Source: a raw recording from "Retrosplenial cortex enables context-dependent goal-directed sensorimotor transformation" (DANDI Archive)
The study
Thirsty head-fixed mice learn to lick for water within 1 s of a 3 ms whisker deflection, but only in one of two background noises, which alternate every 20 trials; licking after a 10 ms tone is always rewarded. The authors ask how context changes the flow of cortical activity from sensation to movement.

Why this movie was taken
It is one of many sessions, not chosen for content. Awake mouse, left dorsal cortex through cleared skull, widefield jRGECO1a (line inferred; brighter means more population calcium; no single cells). One dF/F panel, -3.2% (black) to +7.4% (white), each pixel's 25th percentile subtracted; no haemodynamic correction, so blood volume also alters brightness. 200 frames, 0.15 s each (15 raw frames averaged), 0-29.85 s; 27.8 µm pixels. Anterior right, lateral up, midline at bottom; top right corner is outside the brain. Brown noise (whisker rewarded): 2.9 s whisker, lick ~3.4 s, water; 12.5 s no stimulus, no lick response; 23.8 s tone, lick ~24.5 s, water. Other movements unlisted. Approximate positions (x, y %): whisker S1 (36,42), whisker S2 (34,26), auditory (26,18), tongue/jaw S1 (61,41), tongue/jaw M1 (74,52), anterolateral motor (80,66), whisker M1/M2 (70,81), retrosplenial (43,90).

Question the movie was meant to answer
Does cortical brightness change around the whisker, no-stimulus and tone trials, and if so where and when?

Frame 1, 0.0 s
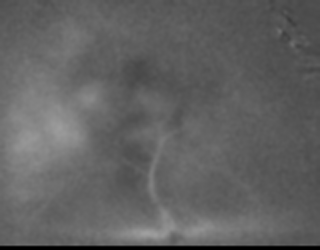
The dorsal cortex of an awake mouse works here as a chain of linked areas. Whisker deflection normally reaches whisker S1 and S2 through the brainstem and thalamus, and tones reach auditory cortex. Frontal areas, including whisker M1/M2, anterolateral motor and tongue/jaw M1, help turn these signals into licking, while tongue and jaw movement feeds back to S1. When neurons and their processes fire, calcium enters and jRGECO1a brightens, so each pixel reports summed local activity, blurred by the indicator's kinetics. The experiment asks how background noise changes this sensation-to-lick flow. Brown noise now makes the whisker stimulus worth a lick.

No listed stimulus has arrived yet, but the cortex is not silent. Posterior cortex, probably including visual areas, is patchily raised by perhaps 2–3% over its own low baseline, with a smaller focus at the posterior edge of the whisker region. Patches within and around somatosensory cortex are lower, and frontal motor cortex is nearly uniform and close to baseline. This probably reflects spontaneous or arousal-related activity, or unlisted movement. A branching surface vessel and the midline, where the large venous sinus runs, also stand out, so blood volume or slight brain motion contributes there, and the retrosplenial signal is ambiguous.

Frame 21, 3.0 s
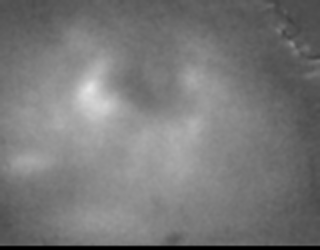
Whisker input has probably just reached cortex, but in a region that was already becoming active. By 3.0 s, about 0.1 s after the deflection, a patch along the posterior side of the whisker region, reaching toward S2, peaks at about 6%. In mice trained on a related task, whisker deflection evokes focal responses in whisker S1 and S2 (PMC8285666); these frames cannot separate the two. The same site was near 3% at 2.7 s, before the stimulus, and near 4.5% in the frame that straddles it. Its last step is no larger than the 2–2.5% jump in several other areas, so only part of the patch is likely to be a sensory response.

Ongoing activity was already large. Cortex anterior to whisker S1 went from 5% at 0.6 s to −2% at 1.1 s and back to 3.5% at 1.8 s, while probable visual cortex brightened and faded. Now much of dorsal cortex rises together, including near tongue/jaw S1, while an area anterior to the whisker patch stays lower. The cranial edge shifts abruptly in the same frame, so early unlisted movement or arousal, before the recorded lick, probably adds to any spreading sensory activity. The vessel and midline signals faded before the stimulus, consistent with a vascular or motion contribution.

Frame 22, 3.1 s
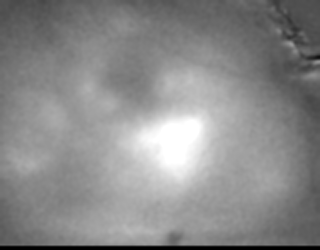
Activity now surges in central somatosensory cortex, medial and posterior to the tongue/jaw S1 marker, at least 0.2 s after the deflection and still before the recorded lick. This area had already risen from about 1% to nearly 4% at 3.0 s, along with much of cortex, and now reaches at least 7.4%, the top of the display. In standard mouse maps, forelimb and hindlimb S1 lie between the whisker and midline regions, so the likeliest cause is an unlisted limb or body movement, perhaps a reaction to the stimulus or preparation to lick. The cranial edge, which shifted at 3.0 s, moves again here, which fits movement. Sensory feedback and motor commands could both contribute. Local spread from whisker S1 is less convincing because the peak lies well away from it and began rising in the same frame.

The whisker patch has meanwhile fallen from about 6% to 4%, so its activity was brief. Frontal cortex near and medial to anterolateral motor rises more modestly, to roughly 3%, which may reflect lick preparation or shared movement and arousal signals. Cortex just anterior to the whisker patch stays relatively low, so the surge is not uniform.

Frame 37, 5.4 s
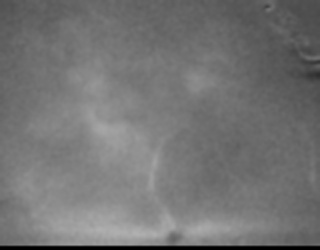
After the lick at about 3.4 s, cortex holds a movement-and-drinking state for about a second and a half, then winds down in steps. Central somatosensory activity stays near the display ceiling, but its peak moves backward and toward the midline at 3.8–4.2 s, returns to the central site at 4.5–4.7 s and reaches the ceiling posteromedially again at 4.8 s. This alternation fits separate activation of forelimb and hindlimb or trunk S1, so it supports the body-movement explanation, although no limb is recorded.

Cortex around and lateral to tongue/jaw S1 stays at about 5% through 4.7 s, with a frontal band near 3.5% reaching anterolateral motor. Tongue and jaw feedback, motor commands and arousal could all contribute. The whisker region and posterolateral cortex are lower, so activation is selective.

Frontal and orofacial activity declines first, from 4.8 s. Presumed hindlimb or trunk S1 is still near 5% at 5.1 s, and a small focus of about 5% appears at the posteromedial edge of whisker S1 at 5.3 s, perhaps from whisking; by 5.4 s only weaker patches remain. The surface vessels and midline brighten from 3.6 s and are still visible at 5.4 s, so motion or blood volume inflates the retrosplenial signal.

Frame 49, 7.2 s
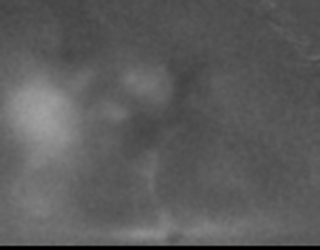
With no listed stimulus, the cortex probably settles into quieter wakefulness after drinking, where local populations fire and fall silent on their own. Most areas drop to near baseline by 5.7–6.3 s. By 6.6 s two separate patches then rise, one in posterolateral cortex, probably visual, and one just anterior and lateral to the whisker S1 marker. The somatosensory patch peaks near 6.9 s and is fading at 7.2 s, while the posterior patch persists at about 3%. Unlisted whisking or snout contact could explain the somatosensory patch, but spontaneous activity fits as well.

At 6.9 s posteromedial cortex, reaching toward retrosplenial, falls well below baseline and recovers by 7.2 s; a smaller medial dip occurred at 5.7 s. Such rapid reversal is faster than typical blood-volume changes, so a brief shared pause in firing is likelier. Frontal motor cortex stays near baseline, giving no sign of another lick. The vessel signal fades late, lagging the cortical collapse, consistent with slow vascular recovery.

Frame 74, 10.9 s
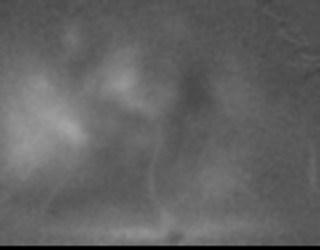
The waiting cortex keeps generating local activity without any listed stimulus, and active regions take turns rather than rising together. From 7.4 s the patch near whisker S1 gives way to a dip of about −1.7% just anterior to the marker, and by 7.8 s a compact 2% focus appears beside that territory, with the dip now medial to it. The posterior, probably visual, patch meanwhile weakens from 3.5% to under 2%. By 8.4 s lateral cortex is low and posteromedial cortex toward retrosplenial is up, with a small focus near tongue/jaw S1. At 8.6 s presumed hindlimb or trunk S1 rises to nearly 3%, and by 9.0 s activity covers whisker and orofacial S1. The cranial edge shifts at 8.4–8.6 and 9.0 s, which fits unlisted body or face movement, though brain motion may distort weak signals.

Posterior activity restarts focally at about 10.1 s and spreads by 10.9 s to over 3%, alongside a 3% patch between the whisker S1 and S2 markers. Whisking or an arousal change could explain this pairing, as could spontaneous network activity. It shows that whisker-region activation alone does not identify a stimulus. Frontal motor cortex rises only faintly, near whisker M1/M2.

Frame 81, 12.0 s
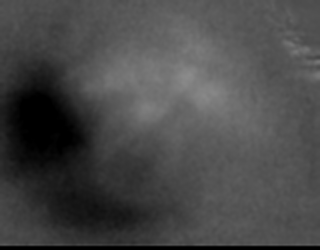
Activity now passes through medial and then lateral cortex while posterior populations quieten in two steps. The retrosplenial region brightens at 11.1 s. By 11.4 s the peak, about 4.5%, lies between it and whisker S1, near the presumed hindlimb or trunk S1 that was active after the lick. The cranial edge shifts sharply in that frame, so an unlisted body movement is the likeliest cause. A spontaneous wave is also possible, although successive activation of separate areas could look the same.

At 11.7 s posteromedial cortex falls to nearly −3% and probable visual cortex to about −2.4%, while the trunk focus persists at 2%. Both partly recover at 11.9 s and drop again at 12.0 s, when visual cortex, about 3% at 10.9 s, reaches the display floor (−3.2% or lower). Activity meanwhile moves to cortex anterior to whisker S1, and by 12.0 s it is a weak band of about 2% reaching tongue/jaw S1. This larger repeat of the 6.9 s dip suggests a shared pause in firing, perhaps through lost thalamic drive or inhibition; blood volume usually changes more slowly than this two-step fall. Frontal cortex remains near baseline.

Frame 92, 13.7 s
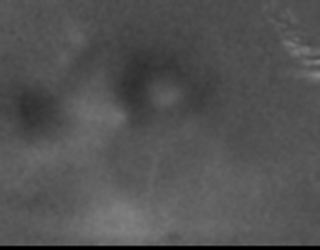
The cortex runs through the no-stimulus trial with internally generated or movement-related activity, but shows no lick-like surge. Before the 12.5 s trial start, a focus near auditory cortex is already up at 12.3 s, and a patch just anterior to whisker S1 reaches about 4% at 12.45 s. With no listed tone, self-made sound, spontaneous activity or fluctuating responses to the background noise could explain the auditory focus.

At 13.1 s a small focus appears between whisker S1 and S2, while cortex anterior to S1 dips. By 13.3 s activity forms an arc of about 4% around the posterior and lateral whisker region and onward anteriorly; at 13.7 s much of it is below baseline, with a weak focus anteriorly and a patch posterior to S1. Whisking or a spontaneous local wave is possible. Frontal motor cortex stays near baseline.

Probable visual cortex flickers between quiet and near-baseline. It almost recovers at 12.15 s, falls to the display floor at 12.75 s together with posteromedial cortex, touches the floor again at 13.2 s and is recovering by 13.7 s. The earlier dip therefore belongs to a train of brief suppressions, too variable for slow blood volume alone, and starting before the trial did.

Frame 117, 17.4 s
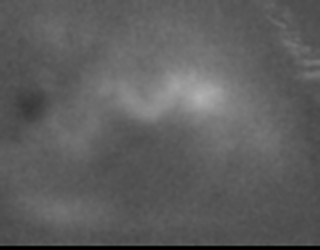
Between trials, the awake cortex swings between local suppression and activation, with no listed stimulus or lick. Presumed hindlimb or trunk S1 rises to about 2.4% at 13.95 s as the cranial edge shifts. After a posteromedial dip at 14.3 s, probable visual cortex falls to the display floor (−3.2% or lower) at 14.4 s and repeatedly until 14.9 s, while cortex lateral to tongue/jaw S1 is active at about 3.5%. By 15.6 s visual cortex has rebounded to 4.5%, so suppression can pass into a burst, perhaps through release from inhibition or returning thalamic drive; an arousal change is also possible. Cortex beside whisker S1 joins the rebound, reaching about 4% at 15.9 s. Weaker patches near S2, auditory cortex and whisker M1/M2 at 16.2 s fit unlisted whisking or spontaneous activity.

At 16.4–16.7 s orofacial and frontal cortex dip, to about −1.8% at their lowest, while presumed trunk S1 rises to nearly 3% and the cranial edge shifts, which suggests another body movement. By 17.4 s an arc from the whisker region to tongue/jaw S1 reaches about 4%, extending weakly toward tongue/jaw M1 and anterolateral motor cortex. A mouth or face movement or spontaneous spread could cause it, and it is weaker than the lick-related surge.

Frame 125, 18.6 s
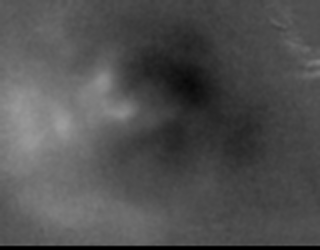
Awake cortex again alternates local activity with local suppression, and this time suppression also reaches orofacial sensorimotor areas. The focus near tongue/jaw S1 peaks at about 4% at 17.6 s, drops within one frame as posteromedial cortex dips to −2.6%, and is back near 4% by 17.9 s. Activity then lies nearer whisker S1 at 18.0–18.3 s and fades by 18.5 s. Successive mouth, lip or snout movements could explain the shift, as could a spontaneous travelling wave. A focus near auditory cortex at 18.0–18.3 s again lacks a listed tone.

Probable visual cortex plunges to the display floor at 18.0 s, is above baseline one frame later, falls again to about −2.5% at 18.3 s and rebounds to about 3% by 18.6 s, together with two foci beside whisker S1. Blood volume cannot plausibly reverse that quickly, so a brief shared loss of firing is likelier. The drops are steep even for jRGECO1a, whose half-decay in mouse visual cortex is about 0.4 s (PMC4846379), so silence alone may not explain their full depth.

At 18.5 s a suppressed band runs from tongue/jaw S1 to tongue/jaw M1. By 18.6 s it has deepened and spread posterolaterally in S1 while remaining weaker in M1. Their joint dip suggests linked populations quieting together, perhaps through inhibition or reduced shared thalamic drive.

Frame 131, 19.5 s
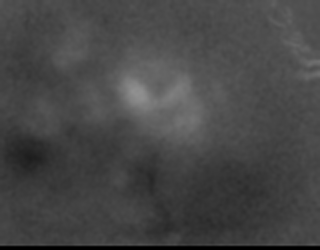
Orofacial somatosensory cortex recovers from its brief suppression while posterior cortex goes quiet, so the two regions exchange states within a second. The suppressed band shifts toward whisker cortex and is still about −2% at 19.1 s, when most of dorsal cortex has sunk to about −1%. The surface vessel and midline also turn darker than their surroundings, so a slow blood-volume change or motion may add to this general lowering. At 19.1 s a small site at the band's medial edge, between whisker S1 and tongue/jaw S1, has already returned to baseline, and by 19.5 s activity forms an arc of about 3% through much of the formerly quiet territory. The dip-then-rebound pattern therefore is not confined to visual cortex. Release from inhibition or returning thalamic drive could explain it; unlisted whisking or mouth movement is an alternative.

The posterior rebound collapses by 18.9 s, after a brief retrosplenial band at 18.8 s. Posteromedial cortex dips to about −2.3% at 19.1 s, partly recovers and dips again at 19.4 s, when cortex toward visual areas falls to nearly −3%, already partly recovering by 19.5 s.

Tongue/jaw M1 only returns near baseline, so its coupling to S1 during the dip does not extend to the rebound. Medial frontal cortex near whisker M1/M2 stays about 1% low, with no lick-like recruitment.

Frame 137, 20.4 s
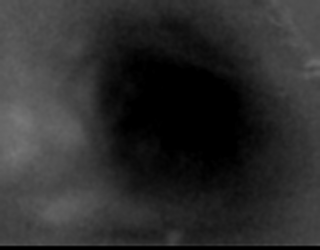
Sensorimotor cortex probably falls into a large shared down state, a brief near-stop in firing, with no listed stimulus or lick. The orofacial S1 activity broadens at 19.6 s, then breaks into an arc around a local dip by 19.8 s. Frontal cortex goes quiet first: suppression between tongue/jaw M1 and anterolateral motor cortex deepens at 20.0–20.1 s, just as cortex between whisker S1 and tongue/jaw S1 bursts to about 2.5–3%.

That burst fades by 20.3 s, and by 20.4 s a region from near whisker S1 through tongue/jaw S1 toward tongue/jaw M1 lies at or below −3.2%. This is the broadest suppression so far. The reversal is too fast for blood volume alone; recruited inhibition, cellular fatigue after the burst or lost thalamic drive could cause it. Posterior, probably visual, cortex stays slightly raised, so the silence is not global. Such alternation resembles slow fluctuations known from quiet or drowsy wakefulness, and weakens the purely movement-based explanation at 19.5 s.

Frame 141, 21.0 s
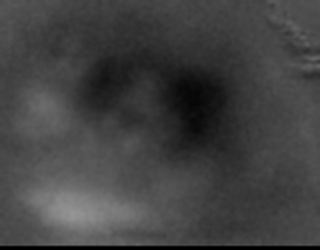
The down state probably spreads forward into frontal motor cortex, then backward into whisker and posterior cortex, before lifting from the medial and frontal side. From 20.4 to 20.7 s, tongue/jaw S1 stays at the display floor (−3.2% or lower), and the core stretches through tongue/jaw M1 to the anterolateral motor region, while cortex near whisker S1 partly recovers. This fits a front of quiet passing between linked areas, although staggered local dips could look similar.

At 20.9 s suppression is most extensive, below −1.5% in nearly two thirds of the imaged cortex. Whisker S1 falls back to about −3% and probable visual cortex drops from 2% to nearly −3% in one frame, while frontal cortex is still low and only presumed hindlimb or trunk S1 is recovering. Visual cortex is back above baseline one frame later. A drop this sharp exceeds what jRGECO1a's roughly 0.4 s half-decay (PMC4846379) easily allows, so motion or blood absorption may contribute.

By 21.0 s posteromedial cortex toward retrosplenial rises to about 3% and frontal cortex is within 1% of baseline, while tongue/jaw S1 is still near −3% and lateral whisker cortex near −2%. The cranial edge distorts then, so movement or arousal may have helped lift the down state from these areas.

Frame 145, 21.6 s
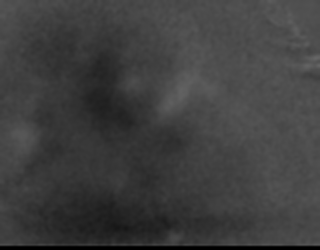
Orofacial sensory cortex leaves its down state last and unevenly, while posteromedial cortex flips from active to quiet. At 21.1 s suppression still spans from lateral whisker cortex, about −1.5%, to tongue/jaw S1, about −3%, with a tail toward tongue/jaw M1. A small site just anterior to the whisker S1 marker has already returned to slightly above baseline inside it. By 21.3 s that site is at baseline and ringed by cortex at −1 to −2%. It is therefore better read as spared or early-recovering than as strongly active; local drive with surround inhibition could produce the ring, as could uneven recovery.

At 21.3 s a narrow strip between whisker S1 and tongue/jaw S1 recovers ahead of its neighbours. By 21.6 s the strip is slightly above baseline and tongue/jaw S1 is level with it or just below, though whisker cortex stays near −1.5%. A vessel could contribute to so thin a strip.

Posteromedial activity, about 3% at 21.1 s, fades and drops to about −2% at 21.6 s. The cranial edge steadies meanwhile, so subsiding movement or arousal may have withdrawn its drive.

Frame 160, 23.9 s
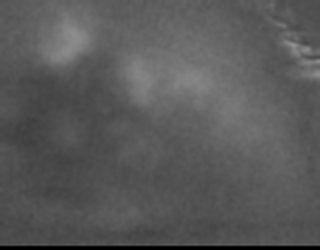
The tone has probably just reached auditory cortex: 0.1 s after it began, a compact patch slightly behind the auditory marker is up to about 2.5%. This site was slightly below baseline at 23.4–23.7 s, so the rise fits fast thalamic drive. However, a similar focus of 2.5% appeared there at 21.9 s without a listed tone, so timing supports an evoked response more strongly than location does.

The tone meets a cortex that is already active. Posteromedial cortex sinks again to about −2.6% at 22.1 s, and tongue/jaw S1 rebounds to nearly 3% at 22.2 s. The remnant of the down state shrinks to a core near whisker S1 by 22.4 s and is gone by 22.8 s, when presumed trunk or limb S1 rises to about 2% as the cranial edge shifts. At 23.4 s, before the tone, an arc of nearly 3% joins whisker cortex to tongue/jaw S1 while posteromedial cortex dips, perhaps during unlisted whisking or mouth movement.

By 23.9 s that arc is weaker, with a faint band toward tongue/jaw M1 and anterolateral motor cortex. This may include lick preparation, but it was partly present before the tone, and the distorted cranial edge suggests movement.

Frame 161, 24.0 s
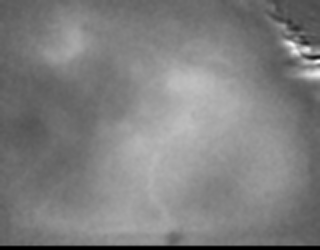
The tone now probably triggers a widespread sensorimotor response, about 0.2 s after onset and roughly half a second before the recorded lick. Auditory cortex rises only from about 2.5% to 3.6%, less than the cortex-wide rise of nearly 2%, while central somatosensory cortex, near baseline one frame earlier, jumps to about 4%. Cortex beside tongue/jaw S1 reaches about 4.5%, and frontal cortex around anterolateral motor about 3%. Whisker M1/M2 rises by about 2% and probable visual cortex by under 1%, so the recruitment is selective.

Central S1 also surged within about 0.3 s of the whisker deflection, though more strongly and focally. Its recruitment by both cues argues against simple spread from whisker S1 and favours a shared reaction, probably an unlisted limb or body movement, with lick preparation and arousal also possible. The cranial edge shifts abruptly in this frame, as it did just after the whisker stimulus, so movement has probably begun well before the lick. The order of somatosensory and frontal activation cannot be resolved, because both rise within one frame.

The retrosplenial rise is less certain: the vessel, midline and cranial edge stand out together, suggesting brain motion, although neuronal recruitment explains the broad rise better than slow blood volume.

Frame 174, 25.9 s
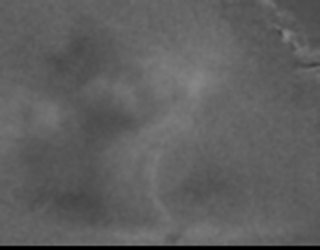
The tone probably hands over to movement, then to licking. Auditory cortex is back near 1% by 24.3 s, below most of cortex and before the recorded lick, while two central somatosensory foci, probably forelimb and hindlimb or trunk S1, climb to about 6%. Just after the lick, at 24.6 s, the peak sits slightly lateral to tongue/jaw S1 near the display ceiling and stays above 5% at 24.9 s, fitting tongue and jaw feedback. Anterolateral motor cortex stays moderately raised through 24.9 s, so preparation, motor command and arousal remain mixed.

The hindlimb or trunk site then surges again, reaching the display ceiling at 25.1–25.2 s, while frontal activity falls to about 1% and orofacial activity to nearly 4%. It can therefore strengthen as the licking network weakens, which favours a separate, unlisted body movement, as after the whisker lick. That burst fades from 25.4 s; at 25.9 s most cortex is near baseline, with weak orofacial activity and small dips posteromedially and beside whisker S1. Vessels and midline brighten most around 24.6–24.9 s, so motion or blood volume again inflates the retrosplenial signal.

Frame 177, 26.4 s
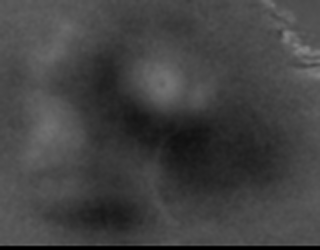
Sensorimotor cortex probably drops into another down state about two seconds after the tone lick, resembling the sequence seen near 20 s. Activity between whisker S1 and tongue/jaw S1 first rises to nearly 3% at 26.1 s, with a weaker tail toward presumed trunk S1. By 26.3 s that burst has faded and the signal has fallen around tongue/jaw M1. By 26.4 s the quiet region, about −2.5% at its core, runs from near S2 around medial S1 to anterolateral motor cortex. Burst-recruited inhibition, cellular fatigue or lost thalamic drive could cause it. Its recurrence hints at a process internal to cortex and thalamus, but two events are too few to show a rhythm, and active suppression of orofacial cortex, known in mice withholding licks (PMC8285666), is another possibility.

Within one frame, cortex lateral to and between the whisker and tongue/jaw S1 markers reactivates as a round island of about 1.5%, half enclosed by the quiet region. As at 21.3 s, focal drive with surround inhibition or patchy recovery could explain it. Posteromedial cortex dips, recovers and dips again from 26.1 to 26.4 s, too quickly for blood volume alone, while probable visual cortex stays slightly raised.

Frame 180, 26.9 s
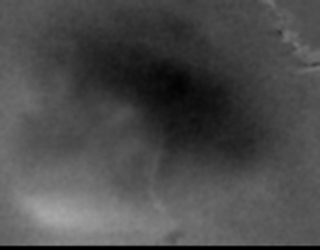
The down state probably engulfs nearly all sensorimotor cortex, then breaks from the posteromedial side. At 26.6 s the signal is lowest, about −3%, in central S1 and toward tongue/jaw M1, and the island beside whisker S1 fades to baseline. By 26.7 s the island is gone, whisker and orofacial S1 reach the display floor, and the quiet region takes in posteromedial cortex, as broad as at 20.9 s. So that reactivation was not the start of recovery; shared loss of thalamic drive or widespread inhibition could have overwhelmed it.

Two posterior sites are spared: a posteromedial one at about 1.3% and a probable visual one near baseline. Within one frame, cortex around the medial one and forward toward retrosplenial rebounds from about −2% to 2–3.5%. Recovery may spread from that site, or common thalamic or arousal drive may return. Blood volume cannot reverse so quickly.

By 26.9 s quiet persists from lateral whisker cortex through tongue/jaw S1 to tongue/jaw M1, while medial frontal cortex near whisker M1/M2 is slightly above baseline. This posteromedial-first recovery resembles 21.0 s, supporting a recurring internal sequence.

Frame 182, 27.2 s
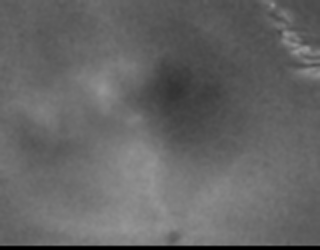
The down state is probably breaking up from its posterior and medial sides, leaving a shrinking pocket of quiet neurons in orofacial S1. At 27.0 s, populations between the whisker S1 and S2 markers jump within one frame from below baseline to about 3%, so this whisker cortex goes from silence to burst. Presumed hindlimb or trunk S1 also activates, and posteromedial activity shifts forward toward retrosplenial before weakening by 27.2 s. These separate foci favour shared thalamic or arousal drive over one spreading recovery front.

The silence around tongue/jaw M1 lifts to near baseline by 27.2 s, whereas a core just posterior and lateral to tongue/jaw S1 remains at about −1%. This region was also among the last to recover near 21 s, so it may lack drive or be held down by stronger inhibition.

The cranial edge distorts sharply at 27.0 s, after the posteromedial rebound had begun. An unlisted movement could therefore have hastened the wider recovery, but probably did not start it.

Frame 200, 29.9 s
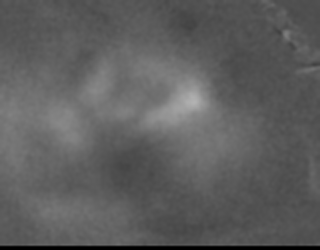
Orofacial and whisker cortex probably keeps switching between suppression and bursts, about once a second, with no listed stimulus or lick. The quiet core near tongue/jaw S1 first deepens again, to about −2.7% at 27.5 s, after a brief posteromedial dip at 27.3 s, so the earlier recovery was incomplete. At 27.6 s presumed hindlimb or trunk S1 bursts to over 4% beside it, with the cranial edge moving, then falls near baseline by 28.1 s. Suppression shifts onto cortex near whisker S1 at 28.5 s; by 28.9 s two foci, up to about 4%, fire around that territory, and whisker S1 itself reaches about 4% at 29.3 s. At 29.4 s tongue/jaw S1 and M1 fall quiet toward anterolateral motor cortex, and by 29.9 s tongue/jaw S1 has rebounded to about 4%, with a band toward whisker S1. The cranial edge is steadier from 28.9 s, favouring internal recurrence, perhaps alternating inhibition and thalamic drive, though small face movements remain possible.

A focus near auditory cortex at 28.5 s again lacks a listed tone. Across the movie, broad sensorimotor surges follow the whisker and tone cues and span their licks, but not the no-stimulus trial. Spontaneous foci can match the presumed sensory responses, so single trials cannot isolate what each cue evoked.

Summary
In awake mouse dorsal cortex, thalamic input drives sensory areas, frontal areas help plan licking, and movement feeds back to somatosensory cortex; jRGECO1a reports their summed calcium. Cortex was already active at 0.0 s. A patch beside whisker S1 was rising before the whisker deflection and reached about 6% just after it, at 3.0 s, as most of cortex rose and the cranial edge shifted. Central somatosensory cortex then surged to the display ceiling at 3.1 s, before the lick, probably with body movement and lick preparation. Orofacial and frontal activity continued to about 4.7 s, and central activity wound down by about 5.5 s. From then to 23.4 s, foci came and went without listed cues. Probable visual cortex repeatedly fell to the display floor and rebounded, orofacial and frontal cortex dipped at 16.4–16.7 s, and sensorimotor cortex entered a broad, probable down state at 20.4 s. The tone was followed by an auditory rise at 23.9 s, sensorimotor and frontal recruitment at 24.0 s and an orofacial peak around the lick at 24.6 s. Another probable down state began at 26.4 s and largely broke up around 27 s, though its orofacial core deepened again at 27.5 s; bursts and dips continued to 29.9 s.

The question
Partly. Brightness rose around both cued trials. After the whisker stimulus it rose beside whisker S1 (3.0 s, partly spontaneous), then in central S1 and more weakly in frontal cortex (3.1–4.7 s). After the tone it rose near auditory cortex (23.9 s), then in central S1, beside tongue/jaw S1 and around anterolateral motor cortex (24.0–24.9 s). The no-stimulus trial showed only local changes, including an arc around the whisker region at 13.3 s and dips in probable visual cortex, with frontal motor cortex near baseline. In another recording from this mouse, a tone without a recorded lick was also followed by strong central, orofacial and frontal activity, whereas an unlicked whisker deflection in unrewarded noise gave only a small rise beside whisker S1. The surge therefore does not by itself report a lick. One trial per type, spontaneous foci, unlisted movement, uncorrected blood volume and 0.15 s sampling prevent separating sensation, preparation and movement. With only brown noise shown, the movie cannot test context.

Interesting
1. Sensorimotor cortex twice went from burst to broad quiet (20.1–21.3 and 26.1–26.9 s), and posteromedial cortex rebounded before orofacial cortex. Comparable dips occur in other recordings from this mouse, and a calcium-insensitive tdTomato mouse shows far fewer sharp one-frame drops in visual and orofacial cortex, so blood or motion alone is unlikely. Local down states, known from quiet wakefulness (PMC5444901), or active orofacial suppression, known in mice withholding licks (PMC8285666), could explain it. I am moderately sure of the suppression, less of true silence or of the order. Record spikes in S1, motor cortex and thalamus with pupil and face video, using haemodynamic correction.

2. A small site beside whisker S1 was spared inside suppression at 21.3 s, near baseline, and active at about 1.5% at 26.4 s. Surround inhibition or uneven recovery could produce this; confidence is low. Image interneurons and pyramidal cells together, then silence the interneurons.

3. Presumed hindlimb or trunk S1 was active around both licks, but also at 8.6, 11.4, 16.5 and 27.6 s without strong orofacial and frontal activity. Outside the cued trials its brightness tracked shifts of the cranial edge (correlation about 0.6), whereas whisker, orofacial, frontal and visual sites did not rise with them. It probably reports posture or limb movement, which can accompany licking; residual brain motion is the main alternative. I am moderately sure of the link to movement, but unsure of its body part. Map the site by limb touch and track paws and trunk.

